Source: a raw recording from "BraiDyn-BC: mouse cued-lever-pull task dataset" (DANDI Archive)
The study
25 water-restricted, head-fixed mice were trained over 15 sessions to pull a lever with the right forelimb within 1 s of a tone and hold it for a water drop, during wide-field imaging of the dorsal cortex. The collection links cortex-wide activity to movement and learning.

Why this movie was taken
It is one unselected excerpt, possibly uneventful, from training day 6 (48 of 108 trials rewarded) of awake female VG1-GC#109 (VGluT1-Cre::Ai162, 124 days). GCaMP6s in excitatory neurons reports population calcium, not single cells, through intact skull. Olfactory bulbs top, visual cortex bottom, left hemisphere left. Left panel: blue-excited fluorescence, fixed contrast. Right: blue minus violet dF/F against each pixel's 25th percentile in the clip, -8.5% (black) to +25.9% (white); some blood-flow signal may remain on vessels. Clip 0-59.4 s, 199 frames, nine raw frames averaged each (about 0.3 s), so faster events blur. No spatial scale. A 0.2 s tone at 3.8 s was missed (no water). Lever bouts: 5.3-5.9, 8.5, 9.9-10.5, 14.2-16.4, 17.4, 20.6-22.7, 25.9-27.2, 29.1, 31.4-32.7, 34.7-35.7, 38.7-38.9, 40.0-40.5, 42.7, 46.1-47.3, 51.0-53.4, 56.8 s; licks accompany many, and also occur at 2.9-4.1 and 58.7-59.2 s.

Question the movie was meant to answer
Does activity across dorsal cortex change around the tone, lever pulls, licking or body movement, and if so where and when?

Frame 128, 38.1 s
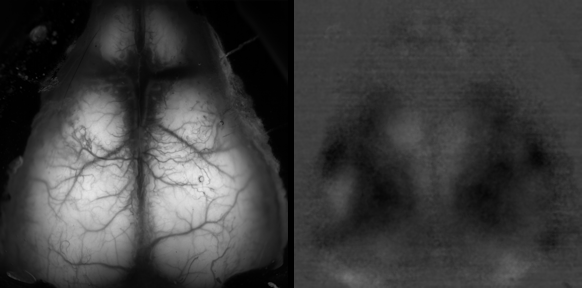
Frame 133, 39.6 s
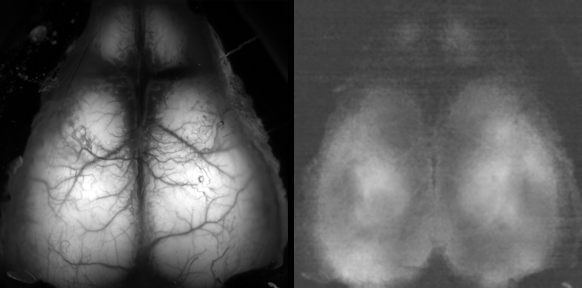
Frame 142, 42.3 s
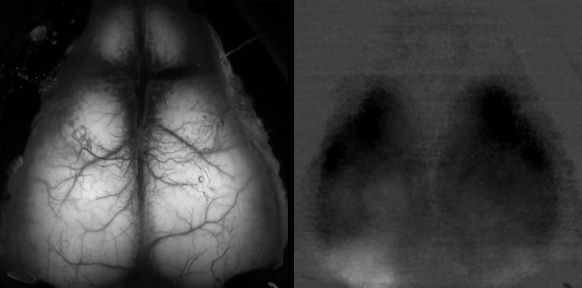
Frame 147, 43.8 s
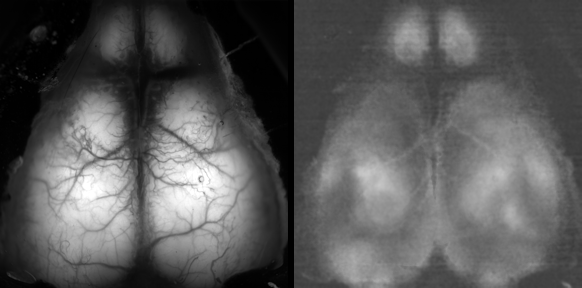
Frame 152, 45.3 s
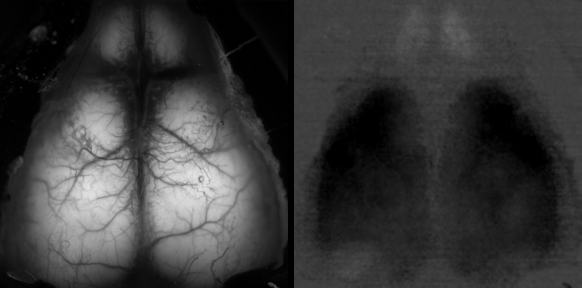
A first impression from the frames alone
Visual cortex stays or becomes active while frontal and lateral cortex is at its lowest. Seen: at 33.9 s two posterior patches are raised while frontal cortex is dark; at 42.3 s left posterior cortex remains raised against a very deep frontal-lateral low; at 45.6 s both posterior patches brighten slightly relative to 45.3 s while the low persists. The 45.6 s rise is not merely slow GCaMP6s decay. The 55.8 s low lacks this pattern, so it is one type of quiet rather than a fixed consequence of it. Inference: visual input or eye movement, arousal decline with area-specific signs, or release from suppression could oppose visual and frontal-somatosensory cortex when a bout ends. An area-dependent error in blood-flow correction remains possible.

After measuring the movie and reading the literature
Visual cortex occasionally stays active during motor-cortex lulls
In a head-fixed mouse working in the dark, visual cortex was clearly active during one of ten deep lulls in frontal and side cortex (9 of 46 lulls over five awake recordings), which is no more often than chance, so these look like occasional coincidences of partly separate signals rather than a tug-of-war.

The tests that a visual-frontal opposition needs came out against it, and its cause could not be tested, because this excerpt has no eye, pupil, eyelid or recorded violet trace. What remains is a real but infrequent coincidence: visual cortex was above its own median in 1 of 10 deep frontal-lateral lulls in this clip, and in 9 of 46 across five awake movies from three mice.

Seen. At 34.2 s both visual patches are 4-6% above baseline in blue light alone while lateral cortex is about 10% below. The right patch rose as frontal cortex fell; the left had been higher and stayed up. At 45.6 s both patches rise 3.5-5 points while lateral cortex stays at its floor. Measurement noise is 0.05 points and ROI choice does not matter, but visual cortex only reaches rank 0.46 of its own range. At 42.3 s the raised left patch is mostly the violet channel plus the tail of an earlier burst.

Processing. Residual motion is worth under 0.2%. Violet subtraction could have made the 42.3 s case but not the other two. Averaging nine frames hides order below 0.3 s. The clip-specific baseline makes "raised" relative, hence the ranks. A 59 s excerpt can make a few coincidences look like a pattern.

Against opposition. Visual and frontal-lateral signals correlate positively in 5 of 5 movies (0.19-0.71). Opposed frames are no commoner than chance in any movie and rarer in three. At bout ends both fall together in 4 of 5. For opposition: deeper lulls had higher visual residuals in the main movie (r -0.67), absent or reversed in the other four, and mouse #51 shows a late, noisy visual rise after bouts. Seven of 12 main lulls come just before the next pull (p 0.017, uncorrected), so "bout end" is an incomplete label; this did not repeat clearly.

Inferred. A shared movement/arousal signal plus a partly independent visual component explains this most simply. The component is bilateral in the three movies of this mouse. The source paper, the nearest known work, says primary visual cortex matches pupil dilation while motor and somatosensory areas relate to the pull. Task imaging was in darkness with a light shield, so visual input is unlikely. Saccade-related input reaches mouse V1 without the retina, but that drive is untested here, and visual and bulb residuals, which a common pupil drive should align, did not agree in two of three movies.

New: only this lull-level description and its rarity. Area-dependent arousal effects, pre-pull negative phases and frontal falls after movement are known.

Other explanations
1. Blood-flow correction error: largely explains 42.3 s; does not explain 34.2 or 45.6 s, which are in blue alone with small inferred violet change. As the whole account 7%. Limit: violet is inferred, not recorded here.
2. Slow GCaMP6s decay: fits 42.3 s and can fit the left patch at 33.9 s (falling from 8 to 4.7). Not the right patch at 33.9 s or either side at 45.6 s, which rise. Whole account 10%.
3. Systematic opposition (release from suppression, or arousal decline of opposite sign): tests came out against it: positive correlations in 5 of 5, fewer opposed frames than chance in 3 of 5, joint fall at bout end in 4 of 5. The main-only depth trend and mouse #51 keep it at 8%.
4. Pupil-linked or saccade-related non-visual drive as source of the visual component: compatible with the best explanation, not competing; untested here, no eye trace in the clip. Perhaps 40% as the driver.
5. External visual input: unlikely because the task ran in darkness with a light shield; stray light or eyelid change not excluded. 5%.
6. Motion: rejected, <0.2%.

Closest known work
Nearest: PMC12307678 (opened), the source: visual and motor areas have different time courses around pulls. Left over: single lulls and their rarity.
PMC5883328 (opened): voltage imaging; V1 depolarises then hyperpolarises with running, barrel cortex hyperpolarises. Same: area-dependent movement effects. Differs: running, voltage, no lull-by-lull account.
PMC9671502 (opened): self-initiated lever pulls, widefield calcium; a negative phase precedes pulls, limb cortex fluctuates far more than visual. Same: lows before pulls, visual less involved. Differs: no visual activation during the low.
PMC9534749 (opened): saccades drive V1 with retinae silenced, via pulvinar. Same: possible cause. Differs: electrophysiology, no frontal measure.
PMC11209646 (opened): pupil correlates positively with voltage from sensorimotor cortex to V1. Same: shared arousal signal. Differs: no dissociation in lulls.
PMC10120783 (opened): decreases in lateral M1 and medial M2 after motorised locomotion. Same: frontal fall after movement. Differs: visual cortex not highlighted.
PMC10506534 (abstract only): saccade-responsive neurons across visual areas.

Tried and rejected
Motion, repeated frames, ROI choice and measurement noise, blood-flow correction as sole cause, bulb link, deeper lulls favouring visual activity (main only), trough just before pull (7 of 12 in main against chance 0.24, p 0.017 uncorrected over five movies; other movies p 0.06-0.87). My first draft counted repeats in 4 of 4 other movies; the stricter criterion gives 3 of 4. Not run: eye, pupil and eyelid regressors, recorded violet traces, whole sessions. Two final searches were refused for quota and motif-literature searches missed the expected papers, so the literature check is incomplete.

